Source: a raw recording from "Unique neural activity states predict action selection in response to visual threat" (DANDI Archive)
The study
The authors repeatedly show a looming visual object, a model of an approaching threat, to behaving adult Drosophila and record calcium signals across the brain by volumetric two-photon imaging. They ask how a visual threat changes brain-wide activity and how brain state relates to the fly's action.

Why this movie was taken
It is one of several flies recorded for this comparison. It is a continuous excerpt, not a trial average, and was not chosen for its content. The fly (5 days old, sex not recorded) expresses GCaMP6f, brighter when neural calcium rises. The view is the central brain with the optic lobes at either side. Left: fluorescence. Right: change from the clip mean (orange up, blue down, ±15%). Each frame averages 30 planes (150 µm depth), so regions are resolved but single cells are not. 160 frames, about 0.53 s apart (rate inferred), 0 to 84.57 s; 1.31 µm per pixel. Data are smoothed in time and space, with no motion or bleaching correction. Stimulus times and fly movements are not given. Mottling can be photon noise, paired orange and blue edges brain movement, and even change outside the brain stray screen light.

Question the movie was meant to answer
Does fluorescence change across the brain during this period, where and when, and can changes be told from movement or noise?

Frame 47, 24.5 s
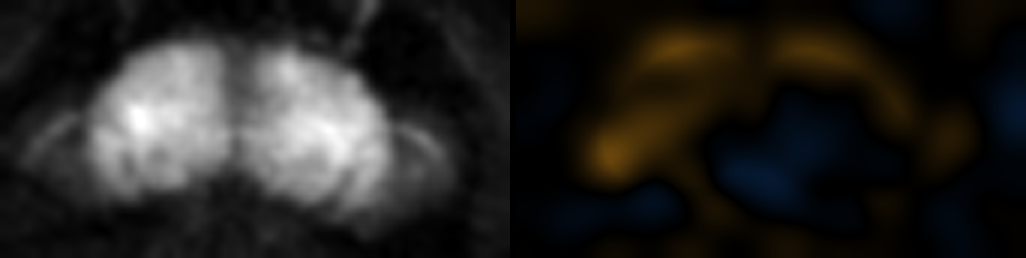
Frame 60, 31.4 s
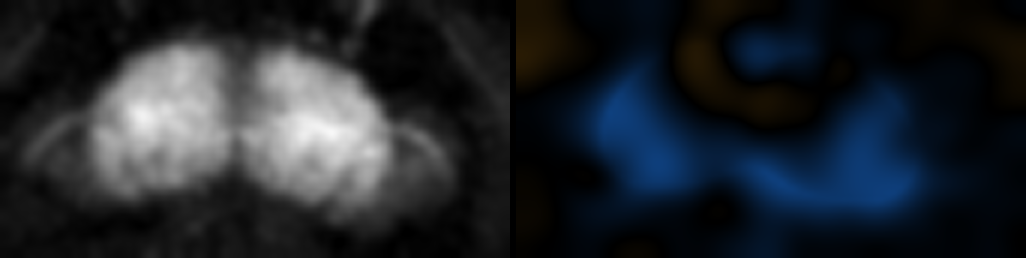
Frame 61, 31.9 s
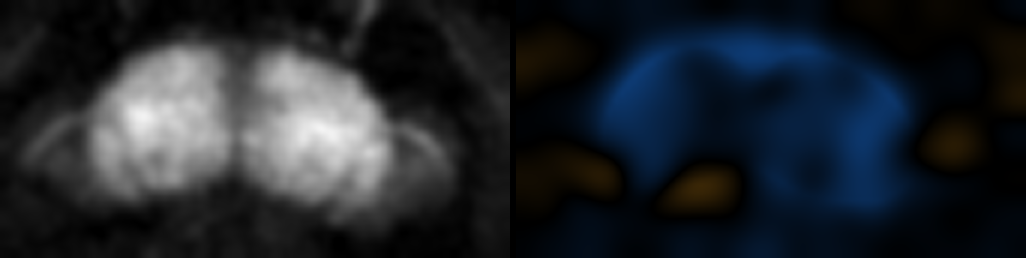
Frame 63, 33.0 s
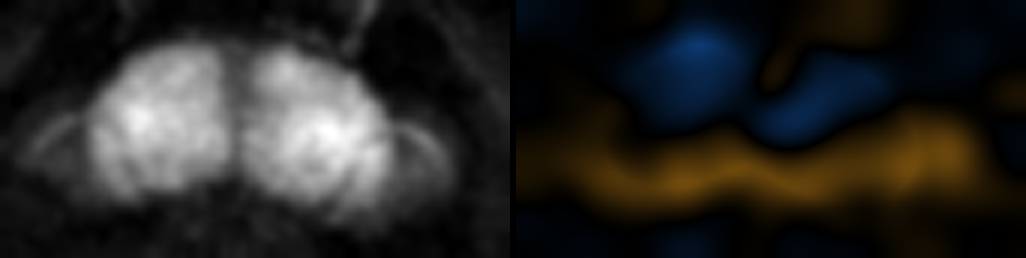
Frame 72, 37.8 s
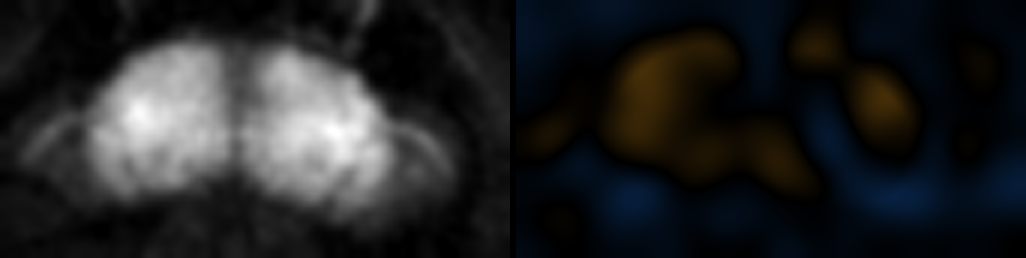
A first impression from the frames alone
Near-regular alternation of about 5 s running for roughly ten cycles. Frames: the first hemisphere's lateral edge or optic lobe is raised near 19.1, 23.9, 28.7, 33.0-33.5, 38.3, 43.1, 48.4, 52.7, 58.0, 61.7-62.8 and 67.5-68.1 s. It is mostly lowered or less raised near 21.3, 26.1, 31.4, 36.2, 41.0, 50.5, 55.3, 60.1 and 64.9-66.0 s (45.7 s is mixed). The spacing is about 4 to 5.5 s, and the spatial pattern differs between cycles (margin pair, centre and rim, one-sided). Neither the roughly 7.5 s loom spacing of other flies nor random motion explains this well. Inference: a periodic body process may displace or tilt the brain, such as proboscis or crop pumping, periodic heartbeat reversal, or a fast heartbeat aliased by the 0.53 s volume rate. A periodic stimulus or a slow neural rhythm is also possible. Caution: contact-sheet frames are about 2.4 s apart, half the apparent period, which can make the alternation look too regular.

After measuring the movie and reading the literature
A fly brain image that widens every five seconds
In the one fly where it was found, the image of the brain widens and narrows slightly about every five seconds and the brightness of its lower and outer parts rises and falls with it, so the rhythm is real but at least partly movement, and a contribution from nerve cells has not been tested.

What decides the matter could not be tested: there are no single imaging planes, calcium-independent channel, body video or stimulus times for this fly. What follows rests on one 85 s clip of one fly; the only comparable clip, from fly-226, does not show the rhythm, and an injection test makes that absence weak.

In this clip the lower neuropil and both optic lobes brighten together about every five seconds, while the upper medial neuropil tends to dim. All 11 of the reader's bright moments are present in the right optic lobe within 0.6 s.

Processing could produce the tempo, though not the whole effect. Smoothing by one volume makes even noise cross its mean about every 4.7 s. Averaging 30 planes hides depth movement and turns tilt into brightness, and the slow volume rate could alias a heartbeat; neither is excluded. But with the smoothing accounted for, the leading component exceeds surrogates in power and regularity. It wanders: one sine fits only 26%, and some regions are no more regular than chance.

The image also changes shape. The two optic-lobe arcs move apart and together by about 1.35 um rms, and 16 of 18 brightness peaks have a widening peak within about a second, against at most 14 by chance. Brightness does not fake this: a static brain given the same smoothed brightness changes yields at most about a quarter of the stretch. Six movement terms predict half of the component on held-out time and two thirds of its in-band part, well beyond 500 surrogates. I therefore take movement to be at least part of the rhythm (about 0.9) and most of it with less confidence (0.62).

Several results count against a purely mechanical reading. After movement is regressed out, a weaker 0.2 Hz excess remains. The measured warp accounts for only about 15% of brightness amplitude. Brightness lags widening by about half a second, as a calcium signal following a body movement might. Unmeasured depth shift or tilt could explain all three.

The driver is inference. Another group pulls out the pulsatile muscle 16 before imaging and finds edge movement artefacts in GFP controls (PMC6395010); that deformation alters fluorescence is also in print. Proboscis or gut pumping and an aliased heartbeat are equally unobserved. Looms are unlikely, since folding at 7.4-7.7 s explains about 3%. The dataset abstract does not mention the rhythm; the paper was not found. What is left as new is one instance of 0.2 Hz widening with matching brightness, best treated as movement until shown otherwise.

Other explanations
1. Real neural calcium rhythm with no movement contribution: about 0.04. For: smooth pattern, net brightness oscillation, residual after movement regression. Against: stretch at the same frequency not reproduced by brightness-only movies.

2. Periodic behaviour giving movement and genuine motor or proprioceptive calcium in comparable amounts: about 0.28. For: 0.5 s lag, residual 0.2 Hz excess, small warp-predicted amplitude. Against: nothing direct; no behaviour record.

3. Loom-driven: about 0.03. For: stimulus times of this fly unknown. Against: intervals of 7.4-7.6 s in other flies; three harmonics at 7.4-7.7 s explain about 3% of PC0, 5 s explains 22%.

4. Smoothing or sparse frame choice only: about 0.02. It sets a similar tempo in any clip, but power and regularity exceed surrogates.

5. Laser, detector or screen light: about 0.01. Opposite signs within the brain; outside-top light peaks at 0.29-0.34 Hz.

Sub-case of movement, not added to the total: a heartbeat near 1.7 or 2.1 Hz aliased by 1.88 volumes/s, about 0.15. The depth average should weaken it but not abolish it; single planes are needed.

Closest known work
Nearest opened: PMC6395010 (matched passages), Aimon 2019, near-whole-brain imaging in adult flies. Methods: the hole where muscle 16 resides is exposed and "the pulsatile piece was pulled out"; movement-artefact components lie on the brain edge, also in GFP controls; antennal lobe and lateral horn voltage oscillations peak at 1.6 Hz. Same: pulsatile head tissue and edge movement artefacts. Left as new: a 0.2 Hz lateral widening with ventral and optic-lobe brightening, one fly.

PMC12214772 (matched passages): rotation, deformation and intervening tissue change fluorescence even of calcium-insensitive proteins. Same principle; larva, free crawling, no 5 s rhythm in those passages.

PMC10168698 (one passage): walk-related global activity after movement correction; no oscillation passage found.

PMC2944847 (not opened, search abstract): mosquito heart reversal and periodic abdominal contraction; a lead only.

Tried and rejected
Translation as the cause: too small. That test alone would have missed the stretch.

Brightness ramps faking stretch: a 5% ramp gives 0.022 px/100 px; brightness-only movies at most 0.055.

Pure movement explaining everything: not supported, since a 0.2 Hz residue remains.

Fly-226 as a coupling control: six affine terms predict its PC0 at -0.09, in-band 0.17, although its vertical shift is coherent with PC0 in band (0.87), so coherence alone is not specific.

The second component in fly-228 is almost pure movement (CV R2 0.96) but has no significant 0.2 Hz peak, so not all brain movement follows this rhythm.

Loom folding: about 3%. A strict single-frequency clock: 26%.

Limits: lagged regressors wrapped two volumes at the clip start; regions were hand-placed.

